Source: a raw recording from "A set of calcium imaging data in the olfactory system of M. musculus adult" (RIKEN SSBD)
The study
In vivo two-photon GCaMP imaging at several stages of the mouse olfactory system, comparing activity during nasal airflow (natural breathing, artificial sniffing or continuous flow) and during odors at several dilutions. Most recordings are narrow strips scanned at about 28 Hz to follow single sniff cycles.

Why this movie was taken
It is one trial of a series pairing guaiacol 1:1000 or acetophenone 1:100 with periodic or continuous airflow. Here it is guaiacol with periodic airflow, one artificial sniff per 0.6 s (odor, dilution and airflow inferred from file labels; sniff period also from the series' signals). The signal is from mitral/tufted cells, probably dendrites in glomeruli (inferred); GCaMP variant not recorded. Both panels show the same 509 x 24 µm strip, 0.66 µm per pixel. Top: fluorescence, lightly smoothed. Bottom: dF/F against the 47-52 s mean, 4 µm blur: black no change, red +30%, yellow +80%, white +150% or more, blue -25%, cyan -50%. Frames are 0.106 s apart, each the mean of 3 scans, covering 47.0-68.8 s of a 76 s recording. Odor onset, about 54 s, is inferred from other trials' timing; its end is unknown. No motion or bleaching correction; detector offset not subtracted. Nobody chose this recording for what it shows; it may be uneventful.

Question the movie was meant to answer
Does mitral/tufted cell fluorescence change during guaiacol with periodic airflow, and if so where, when and in what direction?

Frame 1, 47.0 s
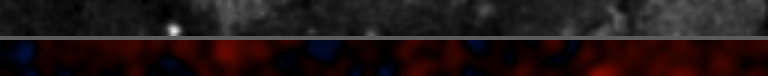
The strip probably crosses several glomeruli of the olfactory bulb, where mitral and tufted cells spread their apical dendrite tufts. Each glomerulus normally collects axons from sensory neurons expressing one odorant receptor. Those axons release glutamate onto the tufts, while periglomerular and short-axon cells inhibit both sides of the synapse. GCaMP reports the calcium that enters as mitral and tufted dendrites depolarize and fire. Airflow alone can drive this pathway, because many sensory neurons also respond to mechanical pressure, so each artificial sniff may deliver a pulse of input every 0.6 s before any odor arrives. The experiment asks what guaiacol adds to that rhythm: excitation in glomeruli whose receptors bind it, suppression through lateral inhibition, or neither.

The cells are now in their pre-odor state, about 7 s before the inferred onset. Resting fluorescence is uneven, with two broader patches of brighter neuropil, probably denser dendritic tufts, and one compact bright spot that could be a soma or a process cut in cross-section. Calcium sits close to baseline: most of the strip is slightly above its mean, notably in and near the brighter neuropil, with small pockets slightly below. That could be one phase of a sniff-driven cycle or shot noise; a single frame cannot separate them.

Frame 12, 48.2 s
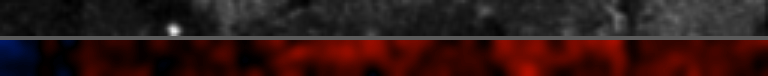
Mitral and tufted dendrites are probably being nudged by airflow alone, since calcium signal rises and falls with roughly the sniff period before odor should have arrived. Much of the strip is above its mean at 47.0, 47.6 and 48.2 s, with lower phases between, close to the 0.6 s spacing expected if each air pulse excites pressure-sensitive sensory neurons and so releases glutamate onto the tufts. Recurrent inhibition and calcium clearance could then bring the signal down before the next sniff.

The evidence is still weak: swings stay within about 20-25% and cover barely two cycles. The two brighter neuropil patches rise at 47.6 s and dip together at 48.0 s, yet at 48.2 s the dimmer neuropil between them and around the branched process rises most. Glomeruli may differ in sniff coupling, but noise could scramble the pattern. Structures hold their lateral positions, though slight focus shifts could mimic such broad changes. No lasting activation or suppression has developed.

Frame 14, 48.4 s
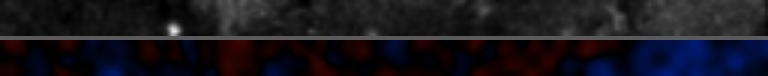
Mitral and tufted dendrites are coming down from the 48.2 s rise, as expected if each air pulse gives only brief excitation. Calcium falls across most of the strip in about 0.2 s: the middle neuropil is still raised at 48.3 s and mixed around baseline by 48.4 s. Less glutamate release between pulses, periglomerular inhibition and calcium extrusion would all contribute.

The fall is not uniform. The broad bright neuropil beyond the branched process is already near baseline at 48.3 s, while tissue on the other side of that process is still raised, and it then drops modestly below its mean. The other bright patch stays slightly above, so the two patches do not always move together. The dark gap beside the process may mark a glomerular border, with separate inputs differing in sniff timing or inhibition. A drop this fast is near the limit of GCaMP decay, so tissue movement with breathing or heartbeat could contribute. Because odor is not yet expected, the dip is not evidence of odor-driven suppression.

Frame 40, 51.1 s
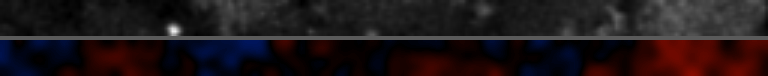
Mitral and tufted dendrites in the broad bright neuropil beyond the branched process still follow the air pulses, and no lasting activation has begun. Calcium there is low at 48.4, 49.7 and 50.2 s and raised at 48.8, 49.4, 50.0, 50.6 and 51.1 s, by about 10% on average across the patch. Peaks about 0.6 s apart strengthen the case for sniff-driven glutamate release, so the present rise is probably one cycle's peak.

The other bright patch follows the pulses about as strongly, with rises at 49.4, 50.0 and 50.7 s that come with the far neuropil's or about 0.1 s after them. By 51.1 s it is slightly low while the far neuropil is high, so single cycles still vary. A slightly later or slower input to that glomerulus would fit. The nearly strip-wide dip at 49.7-49.8 s could reflect a shared pause in input. The compact spot's steadiness argues against a large focus shift, but small airflow-locked movements remain possible.

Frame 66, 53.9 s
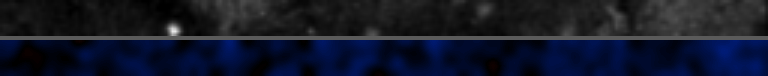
Mitral and tufted dendrites are still cycling around their pre-odor state. Calcium is below its mean across nearly the whole strip at 53.9 s, much as at 52.1 s, and both moments fall at the same point of a 0.6 s cycle. The dip therefore looks like a shared trough between air pulses, not guaiacol suppression arriving early.

Glomeruli join this cycle at slightly different moments. Averaged over the cycles so far, the patch nearer the compact spot lags the far neuropil by only about 0.06 s, while the dimmer neuropil before the branched process leads it by about 0.05 s. Differences this small could come from input strength, airflow arrival or local inhibition, and single cycles vary by as much.

Dimmer neuropil before the branched process rises alone at 51.6 s and is back down by 52.1 s, an unusually large pulse there, perhaps spontaneous activity or noise.

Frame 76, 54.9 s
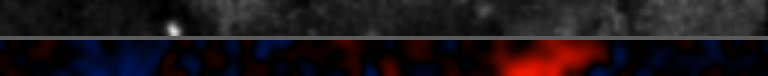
Mitral and tufted dendrites in one patch of dim neuropil, just before the branched process, have abruptly become more active, probably the first guaiacol response. Calcium there is near baseline at 54.7 s and about 30-40% above it at 54.9 s. This is stronger and more sharply bounded than the earlier swings. The active zone is roughly 75-80 µm wide, about the size of one glomerulus, and ends near the branched process, supporting a glomerular border there. Odor-binding receptors on its sensory axons probably drive a burst of glutamate release. The rise comes roughly 0.9 s after the inferred onset, which could reflect odor delivery and the wait for an effective sniff.

Elsewhere the dendrites keep cycling: the far bright neuropil rises at 54.2 and 54.7 s, dips at 54.4 s, and is back near baseline at 54.9 s. The new activation is therefore not a shared airflow peak. With only one raised moment so far, a spontaneous burst remains possible, and lateral suppression is not evident.

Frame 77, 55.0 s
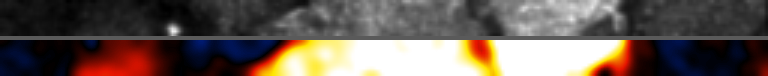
Mitral and tufted dendrites in at least two neighbouring glomeruli have now burst into strong activity, very probably the guaiacol response. In about 0.1 s, calcium in the dim patch before the branched process goes from 15-30% to about 150% or more above baseline, and a wider zone toward the compact spot jumps from baseline to similar levels. So large and local a rise, with the compact spot and far neuropil steady, makes a spontaneous burst or tissue movement unlikely.

A narrow, less active seam separates the zones, probably a glomerular border of periglomerular cells. The first zone spans roughly 85-90 µm, the newer one about 130 µm, so it may hold more than one glomerulus, since mouse glomeruli have a median diameter near 78 µm [PMC12686850]. The first zone's slight lead continues its slightly early phase under airflow alone, and onset latency is known to be set largely by glomerulus [PMC6397951]. Faster sensory input there explains the lead at least as well as greater sensitivity to guaiacol.

Activity stops sharply at the branched process, strengthening the border there. The far bright neuropil stays near or slightly below baseline, within its earlier swings, so lateral suppression remains unproven. Neuropil beyond the compact spot rises about 16%, roughly three times its earlier swings, so a third glomerulus is probably starting to respond.

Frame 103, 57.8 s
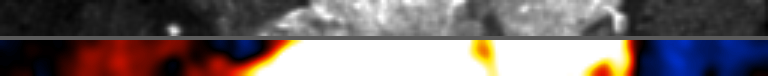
Mitral and tufted dendrites in the two strongest zones now hold the guaiacol response, and each sniff refreshes it. Calcium stays near or above 150% over most of both zones, but fluorescence drops to roughly half to three fifths of its peak at 56.2, 56.8 and 57.4 s, one sniff period apart, and recovers between. Each odor-laden pulse therefore probably renews glutamate release, with only partial calcium clearance before the next. Their outlines barely change, so excitation remains confined to its glomeruli.

A third glomerulus, beyond the compact spot, responds differently. Its calcium jumps to about 50% above baseline at 55.2 s, the first effective pulse, then settles to sniff-paced peaks of 20-25% that return nearly to baseline between. So steep a loss after one or two sniffs suggests adapting sensory input or recruited inhibition, neither of which spreads to the two stronger zones.

The far neuropil sinks over about 0.4 s and from 55.5 s stays roughly 5-16% below baseline, while its sniff swings shrink to about half. This makes odor-linked suppression likely, perhaps through short-axon cells, which release GABA across glomeruli [PMC7304284], and periglomerular cells, although weaker sensory input is also possible. Steady neighbouring structures argue against a focus shift.

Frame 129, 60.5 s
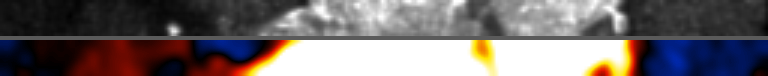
Mitral and tufted dendrites in the responding zones sustain the guaiacol response, still paced by airflow. Calcium falls across both at 58.0, 58.6, 59.2 and 59.8 s, always about one sniff apart, then recovers. It is already high at 58.7 s and 60.5 s, only about 0.1 s after troughs, so each odor-laden pulse probably triggers a fast burst of glutamate release. Fluorescence peaks are about 10% lower than at the start, so adaptation is slight, and some of that loss could be bleaching.

The third glomerulus, beyond the compact spot, follows the same rhythm but now without further decline: its peaks hold at 18-20% above baseline, 0.2-0.3 s after each trough, and it returns to baseline between. Its early drop was therefore a one-time adjustment rather than a continuing loss.

The far neuropil remains below baseline, lowest at the airflow troughs and least low at the peaks, so its own sniff drive persists in weakened form. The edge of the bright patch that faces the active zone also stays about 6% low. Reduced calcium on both flanks fits lateral inhibition, but weaker sensory input or, for part of the decline, bleaching remains possible.

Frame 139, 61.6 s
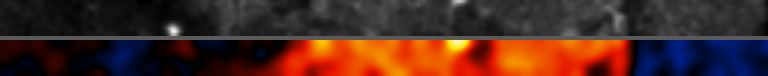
Mitral and tufted dendrites in the responding zones are losing the guaiacol response, probably because odor delivery has ended. Calcium stays above about 150% until 60.9 s, then falls steadily to roughly 40-60% by 61.6 s, passing straight through the point where the next pulse should have restored it. Without fresh glutamate release, what remains is probably calcium clearance and GCaMP's own decay. The zone beside the branched process drops slightly ahead, while a small bright process at the seam stays above 80%.

Airflow itself apparently continues. The far neuropil climbs from below to just above baseline at 61.3-61.4 s, then dips at 61.6 s, matching the phases of its pre-odor peaks and troughs. The low patch on the opposite flank also recovers. This return as the neighbours quieten argues against bleaching and supports released lateral inhibition, although restored sensory input remains possible. One cycle cannot exclude a single missed or weak odor pulse.

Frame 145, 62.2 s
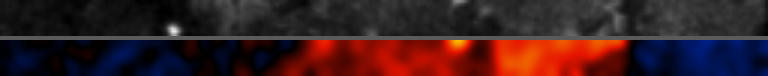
Mitral and tufted dendrites in the zone beside the branched process are excited once more, while those in the wider zone go on quieting. Calcium in the first zone climbs from about 45% to 90-110% above baseline within 0.2 s, then falls to roughly 35-40% by 62.2 s. The wider zone only declines, to about 20%, so the seam very probably separates independently driven glomeruli.

The far neuropil rises slightly above baseline at 61.8-62.0 s and dips at 62.2 s, one sniff after its last trough, so airflow continues. The renewed burst exceeds the pre-odor swings, so guaiacol probably still lingers at this glomerulus's receptors, or its tufts remain unusually excitable after the long response. Its earlier onset does not settle which, because it also led slightly under airflow alone. Why it skipped the preceding pulse is unclear; recovery from receptor adaptation or inhibition could contribute. The earlier account of both zones simply losing their response was therefore premature for this one.

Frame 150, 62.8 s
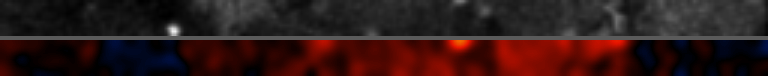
Mitral and tufted dendrites outside the odor-responsive zones are back to airflow-paced cycling, and the two zones no longer burst. The far neuropil recovers from its 62.2 s trough to about 13% above baseline at 62.6 s and is back at baseline by 62.8 s, completing one sniff cycle. The zone beside the branched process shows only a shoulder near 36% at 62.3 s, then eases to about 16%. This pulse therefore probably carried too little guaiacol for another burst, though weak drive may have slowed the decline.

The bright patch nearer the compact spot peaks at 62.7 s, about 0.1 s after the far neuropil, in line with its small lag before odor, perhaps from later or more slowly building input to that glomerulus.

The wider zone decays smoothly to about 11% above baseline, with no sign of the sniff, while the small process at the seam stays higher. So slow a tail suggests residual odor, persistent firing or slow calcium clearance. Neither flank shows lasting suppression, as expected if inhibition has lifted.

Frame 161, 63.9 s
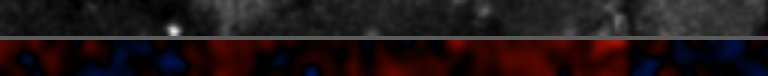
Mitral and tufted dendrites in the zone beside the branched process still give small, sniff-timed responses. Calcium there stands at nearly 20% above baseline at 62.9-63.1 s, falls to about 9% by 63.3-63.4 s, climbs again to about 19% at 63.5 s, then returns to 7% by 63.9 s. Both rises come soon after expected troughs and slightly before the far neuropil's peaks at 63.1 and 63.7 s, the same lead this zone had under airflow alone. Fading guaiacol, or airflow drive returning on top of a decaying signal, would each fit.

The wider zone lacks clear pulses and drifts from about 11% to 3%, while the small seam process falls more steeply. This favours slow calcium clearance over repeated excitation there, and it also means this zone has not regained the response to air pulses that it shared before odor.

The far neuropil swings from about 14% above baseline to baseline within 0.2 s, so neither activation nor suppression persists. The bright patch nearer the compact spot peaks about 0.1 s after the far neuropil at 63.2 s and about 0.1 s before it at 63.6 s, so its small average lag is not fixed from cycle to cycle.

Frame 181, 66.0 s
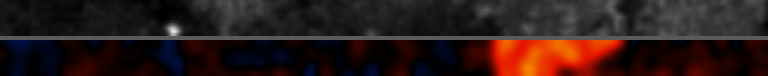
Mitral and tufted dendrites in the zone beside the branched process burst at 66.0 s, after several sniffs of building activity. Their sniff-timed pulses shrink to about 10% above baseline near 64.3 s, then reach about 16% at 64.9 and 65.5 s, each falling back almost to baseline, before jumping to about 36% on average and nearly 60% in places. The 64.9 and 65.5 s pulses already exceed this zone's usual pre-odor swings. The response therefore recovers and strengthens step by step, rather than breaking out of a steady decay.

The burst covers nearly the same width as the first odor response, while the wider zone and far neuropil stay near baseline, so this is probably one glomerulus's tufts recruited together, rather than shared airflow drive or movement. Each pulse comes about 0.2 s after an expected trough, so sniffs probably time them. Growth is unexpected for simply clearing guaiacol. Recovering sensory input, late odor delivery, or more excitable external tufted cells, which burst rhythmically on their own in bulb slices [PMC5776129], could each contribute.

The far neuropil still cycles, peaking about 17% above baseline at 64.9-65.0 s and dipping below it at 65.3 s. The wider zone stays flat, without the airflow swings it showed before odor.

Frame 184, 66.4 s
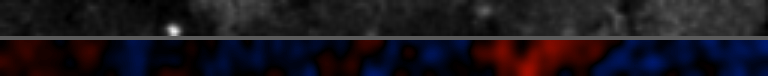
Mitral and tufted dendrites in the zone beside the branched process have ended their burst, which lasted less than one sniff cycle. Calcium holds near its peak until 66.2 s, then falls to about 20% above baseline at 66.3 s and 8-10% by 66.4 s. So rapid a fall suggests that firing stopped abruptly, leaving calcium extrusion and GCaMP decay. The last activity remains in the half away from the branched process, perhaps in its more strongly driven tufts.

The far neuropil is slightly raised at 66.2 s and slightly below baseline at 66.4 s, on time for an airflow trough. This dip is therefore not good evidence of lateral inhibition by the burst, although the shared trough may have hastened the zone's decline.

The burst follows two smaller pulses at the same sniff phase, so it looks like the largest of a series rather than one isolated event. That fits sniff-timed drive better than freely timed spontaneous firing. The wider zone again shows no burst, so the two zones remain functionally separate.

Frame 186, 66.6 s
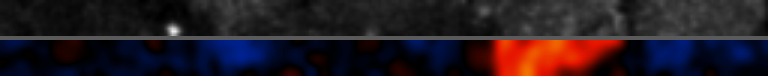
Mitral and tufted dendrites in the zone beside the branched process burst again, about one sniff period after the 66.0 s burst. Calcium there is still only about 9% above baseline at 66.5 s, then jumps to about 31% on average by 66.6 s, across nearly the same width and up to the same oblique edge. So fast and widespread a rise suggests that the glomerulus's tufts are recruited together.

Both bursts come about 0.2 s after expected troughs, as the smaller pulses before them did, so the sniff probably times them. A freely timed spontaneous burst or a single brief odor puff would not explain this repetition. Guaiacol reaching the receptors over several sniffs, or external tufted cells made excitable enough for airflow alone to trigger them, fits better; these cycles cannot separate the two.

The wider zone stays near or slightly below baseline. The far neuropil and the bright patch nearer the compact spot sit roughly 5-8% low, but both were already low at 66.5 s, before the burst, so a shared airflow trough is likelier than lateral inhibition.

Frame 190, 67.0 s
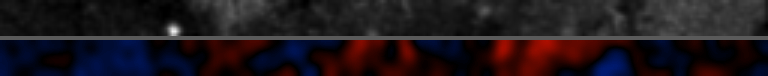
Mitral and tufted dendrites in the zone beside the branched process complete another sniff-length burst, peaking higher than the last. Calcium there climbs to about 46% above baseline on average at 66.7 s, against 36% at 66.0 s, is still about 35% at 66.8 s, then drops to 18% at 66.9 s and 9% by 67.0 s, an expected airflow trough. Bursts ending at nearly the same phase support brief sniff-timed excitation, probably cut short as glutamate release fades and periglomerular inhibition builds. They do not separate lingering guaiacol from heightened excitability.

The far neuropil rises while this burst is near its height, reaching about 15% above baseline at 66.8 s, and returns to baseline by 67.0 s. One glomerulus bursting therefore does not visibly suppress it, and its earlier 66.6 s dip was very probably airflow cycling. The stronger, longer odor response of several zones could still have recruited inhibition.

The bright patch nearer the compact spot peaks around 66.9 s, again slightly after the far neuropil, as it does on average under airflow alone.

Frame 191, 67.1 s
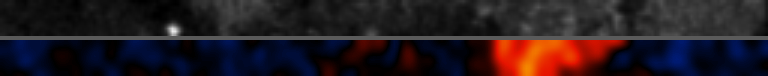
Mitral and tufted dendrites in the zone beside the branched process give a third strong burst in a row, the latest in a series of sniff-timed pulses that has been building since about 64.9 s. Calcium there jumps from about 9% to 32% above baseline on average in about 0.1 s, across nearly the same width and with the same sharp edges, as expected if one glomerulus's tufts are recruited together. The rise is strongest in the half away from the branched process, about 39% against 22%, where activity also lasted longest at 66.3-66.4 s, perhaps because those tufts receive stronger drive.

So many pulses near the sniff period make a single late odor puff or freely timed spontaneous firing unlikely. This rise starts within about 0.1 s of the expected trough, the same early phase seen during odor and, more weakly, under airflow alone in this zone, so the timing looks like ordinary sensory drive to this glomerulus; what has changed is its strength.

The wider zone stays near baseline. The far neuropil dips slightly, as at the 66.6 s onset; because that dip recovered while the burst grew, a shared airflow trough still explains it better than lateral inhibition.

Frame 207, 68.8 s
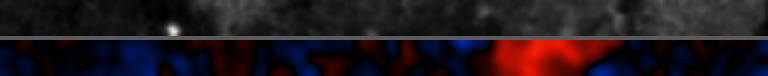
Mitral and tufted dendrites in the zone beside the branched process keep bursting with each sniff, and the bursts grow. Average calcium peaks at about 57% above baseline at 67.2 s, 72% at 67.8 s and 84% at 68.5 s, when the brightest parts reach 110-130%. It falls to about 10% at 67.6 s, 14% at 68.2 s and 19% at 68.8 s, all expected troughs, so calcium left over between bursts adds only a little.

Simply clearing guaiacol should give weakening bursts, so a fading residue alone is unlikely. In a second trial of this series with guaiacol and periodic airflow, the same zone bursts and grows in the same way. With guaiacol in continuous airflow it stays raised with slow, irregular waves, and after acetophenone, which also excites this zone, no growing bursts appear. The after-response therefore depends on guaiacol, while air pulses shape it into bursts; freely spontaneous firing does not fit. Sensory axons recovering from adaptation, external tufted cells becoming more excitable, or a renewed trickle of odor could each produce the growth; none is reported here directly.

The wider zone stays near or slightly below baseline and no longer shows the airflow swings it had before odor, as if its sensory input were still adapted or its tufts inhibited. The far neuropil rises about 12% during the largest burst and settles by 68.8 s, so airflow still paces it without visible lateral inhibition.

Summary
Mitral and tufted cells receive glutamate from sensory axons in receptor-specific glomeruli, while local interneurons limit and spread that input. From 47 to 54.8 s their dendrites across the strip showed small calcium swings at the 0.6 s sniff period. These are very probably airflow-driven, since trials of the series with continuous airflow lack this rhythm before odor. At 54.9 s the zone beside the branched process rose about 15% on average, 30% in places. By 55.0 s it and a wider neighbouring zone reached about 150% or more, very probably responding to guaiacol. A third glomerulus beyond the compact spot jumped to about 50% at 55.2 s, then settled to sniff-paced peaks near 20%. Each pulse renewed excitation in all three, with fluorescence in the two strong zones dropping to about half its peak between sniffs. From about 55.5 s the far neuropil stayed about 11% below baseline on average, with smaller sniff swings, recovering at 61.2-61.4 s as the active zones quietened. The wider zone then decayed to baseline and lost its airflow swings. The first zone burst around 61.8 s and gave pulses that shrank until about 64.3 s. They then grew with the sniffs: about 16% at 64.9 and 65.5 s, 36% at 66.0 s and 84% at 68.5 s (110-130% in places).

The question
Yes. Mitral/tufted fluorescence rose strongly in two neighbouring zones from 54.9-55.0 s until about 61 s, and in a third glomerulus beyond the compact spot as a large first pulse followed by smaller sniff-paced ones (55.0-60.9 s). Fluorescence fell modestly in the far neuropil and slightly at the edge of the bright patch facing the active zone. The far decrease lasts the whole response, reverses at its end and recurs in the other trials checked, so suppression is likely; its cause is not shown. The movie answers where, when and in what direction clearly for excitation, reasonably for suppression, and only partly for cause. Odor onset is inferred and its end is unknown, and this trial has no odor-free control. The unsubtracted detector offset means percentages understate the true changes. The late bursts (64.9-68.8 s) recur in a second guaiacol trial and are absent after acetophenone, so they probably follow from guaiacol, by an unknown route.

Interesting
1. One glomerulus's sniff-timed pulses shrank after odor and then grew (64.9-68.8 s). A second guaiacol trial shows the same growth. With continuous airflow the zone stays raised with slow waves, and acetophenone leaves no such bursts. Recovery from receptor adaptation, more excitable external tufted cells or renewed odor could explain this. I am confident of the growth and its link to guaiacol and airflow, not of its cause. Photoionization measurements of odor, imaging of sensory-axon calcium or glutamate, and stopping airflow after odor would separate these.

2. The wider zone followed the air pulses before odor but not afterwards (about 64-68.8 s), while the far neuropil and the neuropil beyond the compact spot kept cycling. Lasting adaptation of its sensory neurons, which would weaken mechanical as well as odor responses, or lasting inhibition could explain this. I am fairly confident of the loss, which recurs in the second guaiacol trial, and unsure of its mechanism. Imaging sensory axons through the same period would test it.

3. The far neuropil was low during the multi-zone response but not visibly suppressed by later single-zone bursts. Lateral inhibition may need broader or stronger activation, though reduced sensory input could also lower calcium. I am fairly confident of the drop and unsure of its mechanism. Input imaging and silencing of short-axon cells would test it.

4. The two strong zones share a sharp border but differ in timing: the first leads by about 0.1 s at onset and alone bursts later. It also leads in acetophenone trials, and slightly under airflow alone, so the lead probably reflects faster input or circuitry in that glomerulus rather than special sensitivity to guaiacol. I am fairly confident of their independence. A dilution series with anatomical glomerular mapping would test the sensitivity question.

